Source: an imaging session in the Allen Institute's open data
# Noradrenaline axons in motor cortex rise sharply when a water spout is halfway, local neurons mostly when it is near

This mouse was meant to pull a water spout towards itself by activating one neuron in its motor cortex. For most of each trial that neuron was quiet, and the spout crept forward anyway, pushed by noise in the measurement. The accident made a useful experiment. A thirsty animal received hundreds of small, irregularly timed advances towards water that it had not caused, while both its cortical neurons and the noradrenaline axons running among them were being watched.

Both began to respond when the spout was about halfway, but they grew differently. The axons gave their largest reactions to single advances there. A third of the cortical neurons started faintly and climbed steeply as the spout came within reach. The neuron supposedly in control was one of these, and it fired mostly after the spout had arrived. Beneath this sequence, axons and neurons shared a large, second-by-second fluctuation that the task did little to explain.

## The system and the experiment

The locus coeruleus is a small brainstem nucleus that supplies the cortex with noradrenaline. Other work has shown that its cortical axons follow arousal, whisking and walking (Collins and colleagues, eLife, 2023). They also report mismatches between movement and its expected sensory result, and can promote cortical plasticity (Jordan and Keller, eLife, 2023). That makes them a candidate teacher for motor cortex when an animal must discover which activity earns reward.

Here a six-month-old female mouse carried a green calcium indicator, axon-targeted jGCaMP8s, in noradrenergic neurons of the locus coeruleus. Her cortical neurons, presumably mostly excitatory, carried a red one, jRGECO1a. A two-photon microscope followed both colours for 21 minutes in a half-millimetre square of primary motor cortex, 197 µm deep in layer 2/3. The field held 220 active cell bodies.

Each trial began with the spout withdrawing and a tone sounding. Whenever the fluorescence of one chosen cell, the conditioned neuron, exceeded a fixed threshold, the spout could step closer, and brighter signals made it step sooner. Nine steps within ten seconds brought it to the mouth, where a lick released water. The next trial then waited for the neuron to fall quiet. In the published version of this task each step is about 0.7 mm, a pole on the spout lets the whiskers feel its approach, and mice roughly double the conditioned neuron's activity within 40 trials (Daie and colleagues, bioRxiv, 2026).

This mouse earned water on 76 of 113 trials. Her earlier training is not recorded. After trial 20 the gain linking fluorescence to spout speed was cut to a third, and responses to steps and water below come from those slower trials unless stated. Response sizes are percentage changes in fluorescence, not directly comparable between the two colours, and bracketed ranges are 95% confidence intervals.

## The axons behave largely as one channel

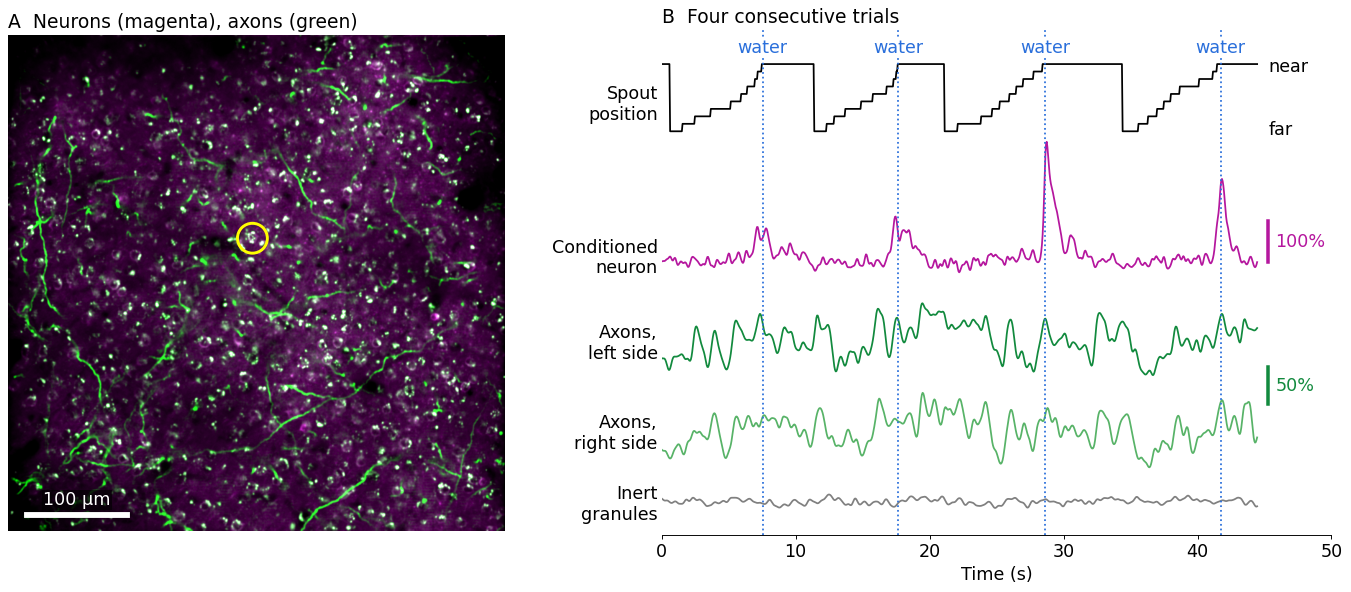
Thin green axons wander among the cell bodies (A; the conditioned neuron is circled). The white specks are granules that glow in both colours and are presumed not to report activity. They show what movement and optics alone do to a small bright object.

The axons were seldom still (B). Their pooled signal ranged from about 35% below its mean to 39% above it, with roughly 17 distinct peaks a minute, each about 0.9 s wide and with no clear rhythm. Only 15% of the peaks fell within a second of water, close to the 12% expected by chance.

Axons on the left and right sides of the field rose and fell together, with a correlation of about 0.8. Granules on the two sides reached only about 0.1. Among the 14 best-sampled axon segments the median correlation was 0.23 as measured, but an estimated 0.86 once their considerable photon noise was allowed for. It was the same for segments less than 150 µm apart (0.87) and more than 300 µm apart (0.88).

The whole patch therefore received much the same noradrenergic message. Synchronous firing in the locus coeruleus would explain this, and would match the shared signal that Collins and colleagues found across millimetres of cortex. So would a few widely branching parent neurons, and a single imaging plane cannot tell these apart.

## Single steps excite the axons, most of all halfway

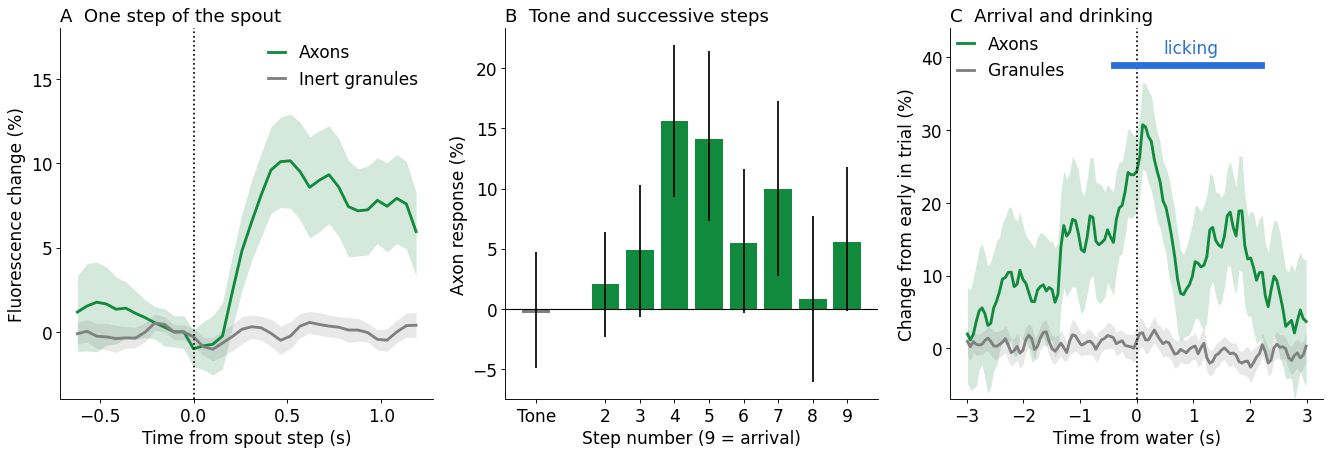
The second to sixth steps of each trial came at irregular intervals, typically 0.6 to 1.9 s apart. The axons showed no build-up before them. About 0.2 s after a step they began to brighten, peaking at 0.5 s (A). Over 454 steps the response averaged 8.4% (6.2 to 10.9), larger than in any of 1,000 sets of randomly displaced times. The granules changed by 0.1%. Upward flickers of the conditioned neuron's signal that did not move the spout produced no response.

The steps were nominally identical, but the axons did not treat them alike (B). The second and third drew 3.5%, and the fourth and fifth drew 15%. Later steps added less, on top of an already raised level. The response did not habituate: it was 7% in trials 21 to 67 and 10% afterwards, when most trials failed. The opening tone, by contrast, drew nothing measurable (0%, −5 to 4). The withdrawal of the spout drew nothing after a reward (1%, −4 to 6), but 12% (3 to 22) after a failed trial.

The sound of the spout's motor alone is thus a poor explanation. The simplest guess is that the fourth step brings the spout assembly within range of the whiskers. Another is that the axons favour promising events, but this fits less well, since a retreating spout could also excite them.

The axons also followed brain motion, the small shifts of the tissue that betray a stirring mouse. They rose 13% after the half of the steps followed by more motion and 4% after the stiller half. A similar gap appeared at random moments, however, and about four-fifths of the step response remained with motion accounted for. Subtler orienting, such as whisking, could still contribute.

## Most of the reward signal comes before the reward

The axons climbed as the spout closed in (C). Just before water, when the mouse was usually licking already, they stood 24% above their early-trial level, and they peaked at 29% about 0.15 s after it. That is quicker than their response to a step, so even the peak probably owes little to the water. Within a second they had fallen to 10%, although the mouse was licking six times a second. A smaller second rise followed during drinking.

Scarcity did not detectably enlarge the response. Averaged over the second around water, it was 25 to 29% while nearly every trial succeeded, and 20% (5 to 34) for the 11 rewards scattered among the late failures. At the unsignalled moment when a trial ran out of time, the axons showed no clear burst or dip (−3%, −11 to 5).

Cortex-projecting locus coeruleus neurons do carry reward prediction errors in a choice task (Su and colleagues, Nature, 2026). The present result need not conflict with that. An arriving spout always yielded water, so any surprise belonged to the approach, which is where the axons responded. Touch, anticipation and preparation to lick would fit equally well, and no reward was withheld to separate these readings.

## Cortical neurons start faintly and climb as the spout nears

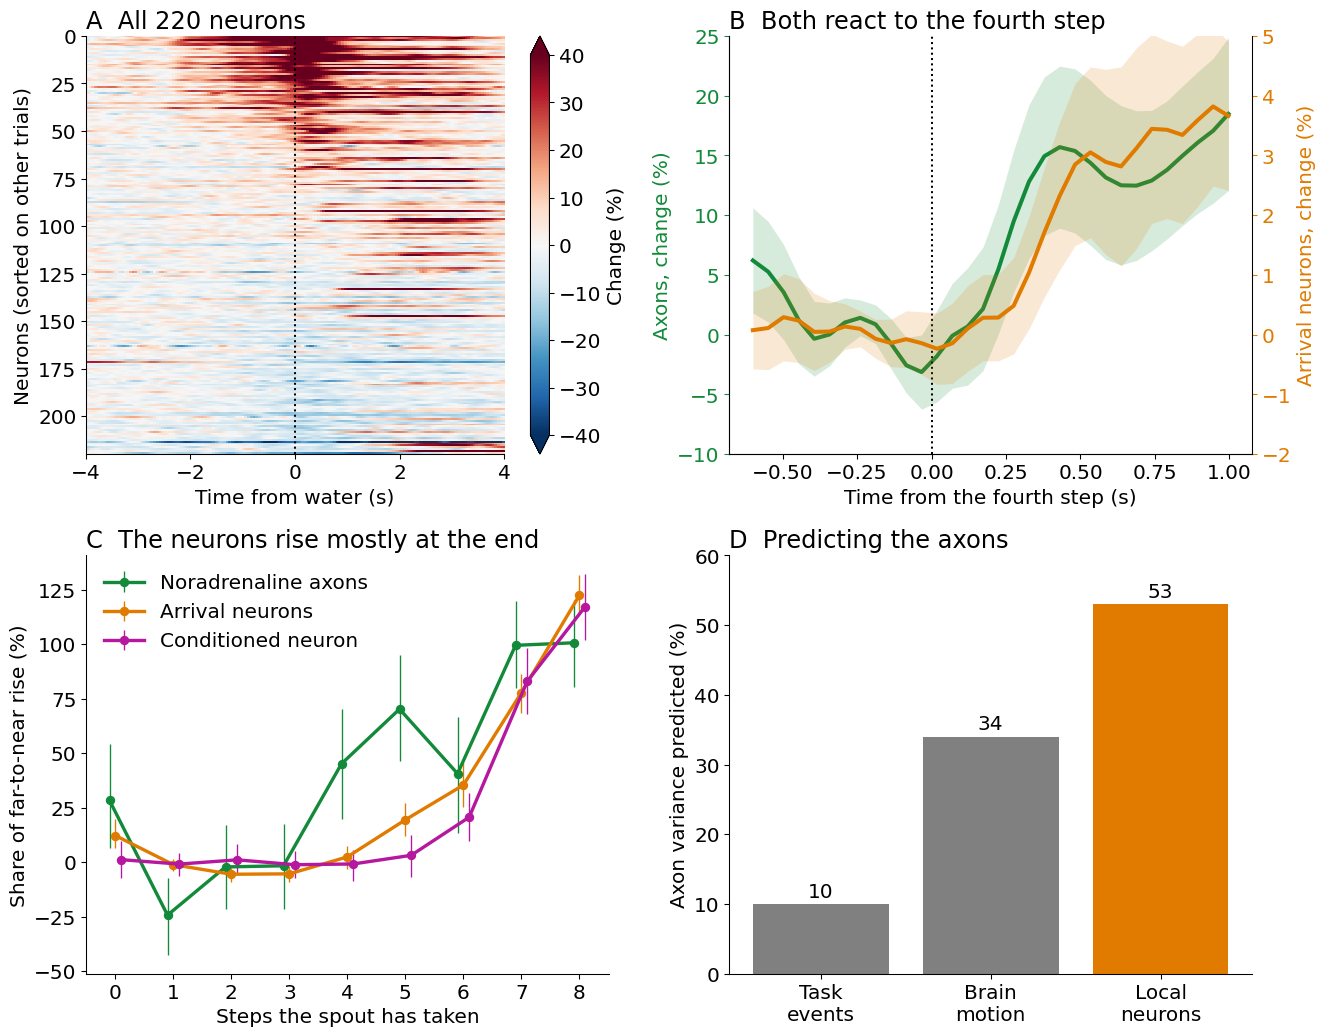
Around the arrival of water, 70 of the 220 neurons (32%) became more active, by a median of about 20% (A). These are the arrival neurons. Up to 57 (26%) became less active, by a median of 7%. That count is fragile, because the glow around each cell brightens at arrival and must be subtracted: a milder subtraction halves it, whereas the arrival neurons appear with or without any. Cells identified on half the trials kept their sign on the other half. Only a handful of neurons were detectably excited by the start of a trial.

The arrival neurons followed distance more than time. On held-out trials, spout position predicted 39% of the variance in their joint activity during the wait, and time since the tone predicted 18%. As a group they began to rise at the fourth step, about 0.1 s behind the axons, but by only 3% (B; note the two scales). The cortical population as a whole marked that step about as reliably as the axons did.

The difference lay in how the two signals grew (C). After four steps the axons had completed 45% (20 to 70) of their far-to-near rise, and the arrival neurons only 2% (−3 to 7). The indicators may exaggerate this contrast, because jGCaMP8s is very sensitive and saturates early (Zhang and colleagues, Nature, 2023). The neurons climbed most steeply from the seventh step, and the tongue almost never touched the spout before then. They probably take part in preparing and making the movements that meet it.

Large calcium events were sparse. The median neuron produced 0.9 a minute, each roughly doubling its fluorescence and lasting about 0.7 s at half height. The busiest tenth of the cells produced about a third of all such events. Single spikes would mostly have gone unseen.

Cells with different roles were intermingled. An arrival neuron's nearest neighbour was another arrival neuron 37% of the time, no more than chance would allow (32%). Average correlations between cells were tiny and barely depended on distance: 0.016 at 15 to 50 µm and 0.009 beyond 300 µm.

Rewards that looked alike were not always alike to the cortex. About 20 scattered neurons varied together during drinking. They rose by 63% after the 12 rewards that drove them most, peaking 2.4 s after water, against 18% after the other 64. Neither the axons nor the number of licks differed clearly on those trials. An occasional unrecorded action, perhaps of a forelimb, is a plausible cause.

## Neurons and axons share a state the task does not explain

Spout movements, tones, water and licks together predicted 62% of the variance in the arrival neurons' joint activity over the session. They predicted only 10% of the variance in the axons. Yet the axons were far from random: the 220 neurons predicted 53% of their variance on held-out trials (D). Brain motion alone predicted 34%, so much of the shared state goes with movement.

With task events and brain motion accounted for, the neurons still predicted a quarter of what remained. The coupling of single cells was weak and mostly positive: 68 neurons rose with the axons and 26 fell. Neurons excited at arrival tended to be the ones that rose (rank correlation 0.56). A similar division between cells thus appears both at reward and in the unprompted fluctuations between rewards.

Light leaking between the colours is an unlikely cause. The neurons predicted almost none of the granules' fluctuations, and a neuron's coupling did not depend on how close it lay to a labelled axon. The 82 cells more than 15 µm from any such axon still predicted 35% on their own.

It is tempting to conclude that noradrenaline drives these neurons, but the timing argues for caution. Brain motion led the axons by about 0.15 s, and the arrival neurons trailed them by only 0.1 s, a gap that two different indicators could produce. The likeliest mechanism is a common command, accompanying brief bouts of movement and alertness, that reaches both the locus coeruleus and motor cortex. Noradrenaline would then be delivered just when one particular set of cortical cells is active and a smaller set is quiet.

## The conditioned neuron followed the spout more than it led it

The conditioned neuron was a strong but ordinary arrival neuron. Its 56% rise around water ranked tenth in the field, and its activity correlated at 0.63 with the average of the other arrival neurons. It was clearly active at only 5% of the first six steps. That share rose to 19% at the seventh step, 53% at the eighth and 77% at the ninth. On rewarded trials, 76% of its activity above rest came after the spout had arrived, when it could no longer help.

Its partners appear to have been in place before the task. Forty of the neurons were also followed in a short recording several minutes earlier. In its first 50 s, before any test tones, the conditioned neuron already correlated at 0.74 with the future arrival neurons and at 0.26 with the others. The wider pattern of which pairs fired together also resembled that in the task (correlation 0.36, above all shuffles). This rests on a single bout of activity, but later bouts in that recording looked alike, which suggests that the task recruited an existing group.

The neuron showed no sign of learning. Across the rewarded trials from 21 to 67, its activity in the last second of the approach had no upward trend (rank correlation −0.10), nor did it across the first 20. It also stayed near rest early in the trial, when firing would have saved the most time.

## Noise earned the water, and dimming took it away

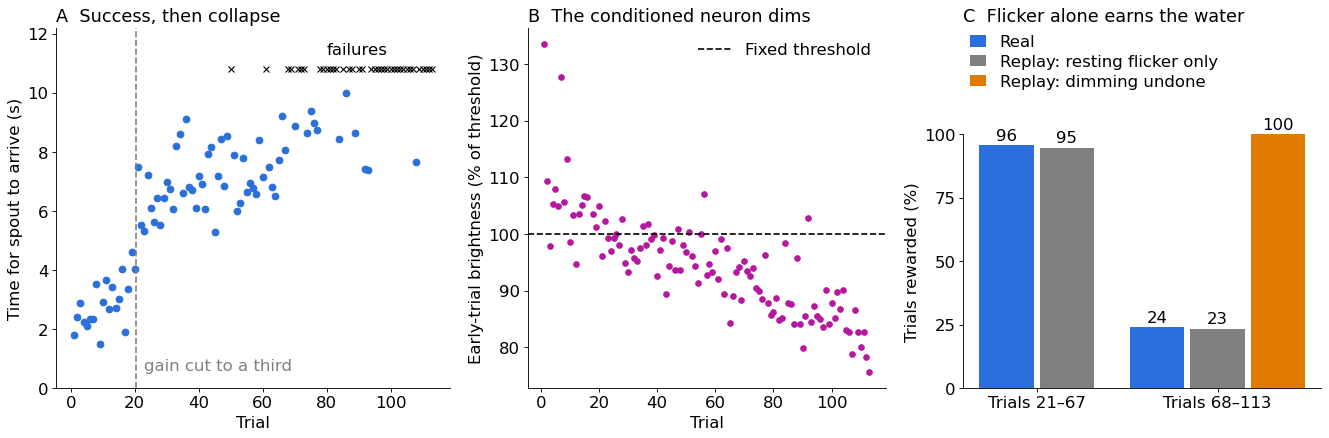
The behaviour looks like a mouse that coped with a harder task and then gave up (A). The first 20 trials all succeeded, in a median of 2.8 s. After the gain was cut, 45 of 47 succeeded, in 6.8 s. Of the last 46, only 11 did.

Both the success and the collapse have a simpler cause. The threshold lay inside the frame-to-frame flicker of the resting neuron's signal, which was almost entirely measurement noise. Replaying the recorded signal through the spout's control rule reproduces the outcome of 108 of the 113 trials. Replaying only resting flicker, with every burst removed, succeeds on 95% of the middle trials and 23% of the late ones. The real figures were 96% and 24% (C). The neuron's bursts did contribute a little: they brought water about one second sooner, and with them left in, the replay wins a third of the late trials.

Meanwhile the whole field dimmed by about 22%, probably through bleaching or a slow optical loss; the inert granules faded too. The neuron's resting signal sank away from the threshold (B), and the spout slowed. With the dimming since trial 21 undone, the same recorded activity succeeds in replay on all 46 late trials.

The mouse had not lost interest. When the spout did arrive late in the session, she licked within a median of 0.11 s, just as before, and she licked it on seven of the nine late trials that stalled one step short. The arrival neurons responded as strongly as they had in the first trials (26% against 24%). The loop had become a trap: the conditioned neuron fired when the spout came near, and the spout now seldom came near.

## What this suggests

This one session shows a noradrenergic input that is nearly uniform across a patch of motor cortex, sensitive to small movements of an approaching spout, and closely tied to body movement and to an intermingled set of cortical neurons. It does not show that noradrenaline causes any cortical activity. Axonal calcium is only a proxy for release, and face and limb movements were not measured.

As a guess, the same facts may explain why the conditioned neuron did not learn. A signal broadcast to every cell can teach one neuron only if that neuron's activity reliably comes before good news. Here most advances of the spout, and the axonal responses they drew, came while the conditioned neuron was quiet. When it did fire, dozens of its neighbours fired too. The circuit received plenty of news about approaching water and very little evidence about which cell was responsible.

